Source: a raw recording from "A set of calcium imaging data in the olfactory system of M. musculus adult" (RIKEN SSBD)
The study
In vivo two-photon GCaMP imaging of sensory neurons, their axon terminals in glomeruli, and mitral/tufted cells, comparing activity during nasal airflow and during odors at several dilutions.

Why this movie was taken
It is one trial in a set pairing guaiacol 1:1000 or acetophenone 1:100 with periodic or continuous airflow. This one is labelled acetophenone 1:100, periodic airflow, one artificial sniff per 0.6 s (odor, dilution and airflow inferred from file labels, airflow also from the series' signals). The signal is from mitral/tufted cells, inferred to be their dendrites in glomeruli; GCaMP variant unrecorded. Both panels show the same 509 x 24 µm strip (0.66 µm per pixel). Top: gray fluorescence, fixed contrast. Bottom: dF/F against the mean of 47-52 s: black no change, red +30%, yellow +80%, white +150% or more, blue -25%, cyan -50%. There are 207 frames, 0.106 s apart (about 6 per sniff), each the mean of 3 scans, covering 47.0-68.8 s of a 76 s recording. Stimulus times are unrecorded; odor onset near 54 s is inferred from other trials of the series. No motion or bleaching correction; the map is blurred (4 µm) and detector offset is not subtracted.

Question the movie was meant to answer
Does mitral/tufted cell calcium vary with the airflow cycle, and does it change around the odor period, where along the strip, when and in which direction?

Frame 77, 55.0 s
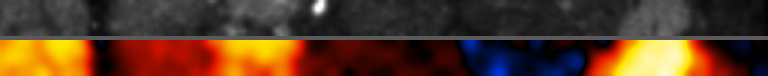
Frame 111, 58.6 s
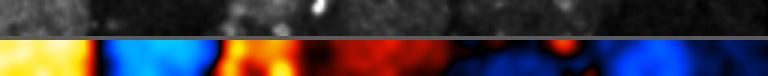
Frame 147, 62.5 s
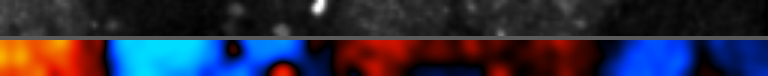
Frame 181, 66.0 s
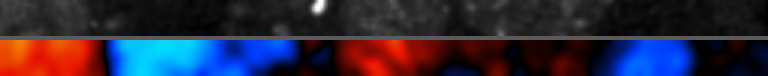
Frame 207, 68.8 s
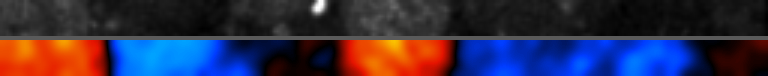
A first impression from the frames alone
The post-odor airflow pulses build up over several sniffs, and a small pulse already has the new timing in the cycle the notes called missed. Seen: after odor drive collapses near 60.5 s, the kymograph shows a weak pulse near 61.0 s, a dip below the mean near 61.4 s, a larger pulse near 61.6-61.7 s, and still larger pulses by 62.3-63 s. Spacing is about one sniff, so the weak pulse belongs to the later, half-sniff-shifted series. This corrects the note that the near end skipped the first airflow cycle, at least at this line. Inference: simple post-inhibitory rebound should be largest at first, so gradual growth fits release from a decaying inhibition, recovering receptor axons, or cycle-by-cycle facilitation better. Residual odor alone should shrink from the start unless adaptation recovers in parallel.

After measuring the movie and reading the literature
Early small pulse mostly belongs to neighbouring strip
In two of two trials, after the smell ended one brain glomerulus almost missed an air pulse and then answered more strongly over about three pulses, while the small early pulse seen at its edge came mostly from a separate neighbouring strip that answered at nearly full strength at once.

What could not be tested comes first: odor concentration at the nose, receptor input and inhibition were not recorded, so no cause is shown. The evidence is two acetophenone periodic trials of the same strip and four controls; the number of animals is unknown.

The first reader saw, at the edge of the near-end glomerulus, a weak pulse at 61.0 s followed by larger ones, and concluded that the glomerulus had not skipped its first post-odor air cycle. The pulse is real in 2 of 2 trials but mostly belongs elsewhere. A dim strip beside the glomerulus restarts at 61.02 s (61.23 s in the replicate) at 83-87% of its later maximum, peaking about 0.1 s ahead. The pulse map concentrates there, and a mixture of about two-thirds near and one-third strip reproduces the line. In the whole near glomerulus the pulse has a prominence of 0.03 and 0.01, against 1.09 and 0.88 in the strip. A faint peak of about 0.1 remains in its border-side half in both trials, spill or a weak response. The glomerulus therefore nearly, not provably wholly, missed the cycle. What the strip is anatomically is unknown.

A build-up remains in the near glomerulus in 2 of 2 trials: 1.44, 1.95, 2.07 and 1.39, 1.60, 1.90, then decline. Simulated sampling of constant pulses does not give so small a first pulse; the second is within its range. Averaging three scans and about six frames per sniff limit timing, spatial blur aggravates mixing on the displayed map, and the excerpt ends before recovery.

Much limits the claim. Of four compartments pulsing after acetophenone, only this one clearly builds up; mid and right have their largest main pulse first. The shift by half a cycle is not a device shift, since right keeps its phase. Yet excitation alone does not produce it: third and far were excited by acetophenone, and left and far by guaiacol, without enlarged shifted pulses.

Continuous acetophenone air gives no pulse train but a slow rise in near and mid. I infer residual odor on a recovering pathway (about 0.45). Release from inhibition without odor is close (about 0.3) and gains from right's regrowth after guaiacol. Known dilution and adaptation delays are far below 0.3 s (PMC4672005), which counts against a plain dilution account.

The source text was unavailable, and an odor-afterimage paper could not be opened. The firm result is a correction: a sampling line across two compartments made one glomerulus seem to have a clear early pulse.

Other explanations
(a) Release from decaying inhibition without residual odor, about 0.3. For: slow bulb-wide recovery in trial 34; after guaiacol suppression the right glomerulus, in its old phase, regrows 0.41, 0.53, 0.65, 0.68 in file 40 (before odor 0.53) and 0.48, 0.58, 0.55, 0.59 in file 39, a small multi-sniff recovery. Against: in near and mid under guaiacol there is no comparable overshoot (near 0.39 v 0.37 before, file 40); it does not itself explain the half-cycle shift.
(b) Recovery of receptor axons alone with ordinary airflow input, about 0.15. Against: pre-odor airflow response was far smaller and half a cycle away.
(c) Cycle-by-cycle facilitation, about 0.05. Against: pulses decline after the third or fourth at an unchanged rate.
(d) Simple rebound, about 0.05 for near, whose first pulse is small; still open for mid and right, whose first main pulse is largest.
(e) Air-clock shift at offset: contradicted by right (0.51 before and after).
(f) Sampling at 5.65 frames per sniff: simulated, does not give the small first pulse.
(g) Motion: the bright spot moves about 0.2 px SD (0.13 um) at 60.5-63.5 s, too little to create the pulses.

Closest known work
Nearest opened: PMC4672005 (passages): mitral/tufted responses become smaller and later with dilution and with repeated sniffs. Same: sniff-by-sniff amplitude and timing depend on concentration and history. Differs: delays of ms to tens of ms; no post-odor build-up in the passages read.
PMC8474650 (passages): mitral/tufted adaptation arises in the bulb; recovery time left open. Differs: 3 s pulses, not sniff-resolved post-odor activity.
PMC6397952 (passages): cells responding to concentration decrements. Differs: no multi-sniff growth in the passages read.
PMC7378796 (passages): sniff-locking of receptor and mitral/tufted signals; no post-odor build-up there.
PMC3027679 (passages): nasal flow rate reshapes odor responses; same caveat.
PMC3761593 (odor 'afterimage'): could not be opened; known only from its citation, a lead.
Left as new, pending the unread papers: one glomerulus with small-then-larger, half-cycle-shifted post-odor pulses beside a strip that restarts a cycle earlier.

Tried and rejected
A full pulse in the near glomerulus at 61 s: rejected (prominence 0.03 and 0.01 over px 0-70), though a 0.1 trace remains at px 40-70. Near-only regression of the line: no peak. Sampling alias, zero clipping and motion: checked, insufficient. Air-clock shift: rejected. Build-up as a rule across glomeruli: rejected. Prior excitation as sufficient cause: rejected by third, far and the guaiacol-driven left. A check failed on a syntax error and gave nothing.

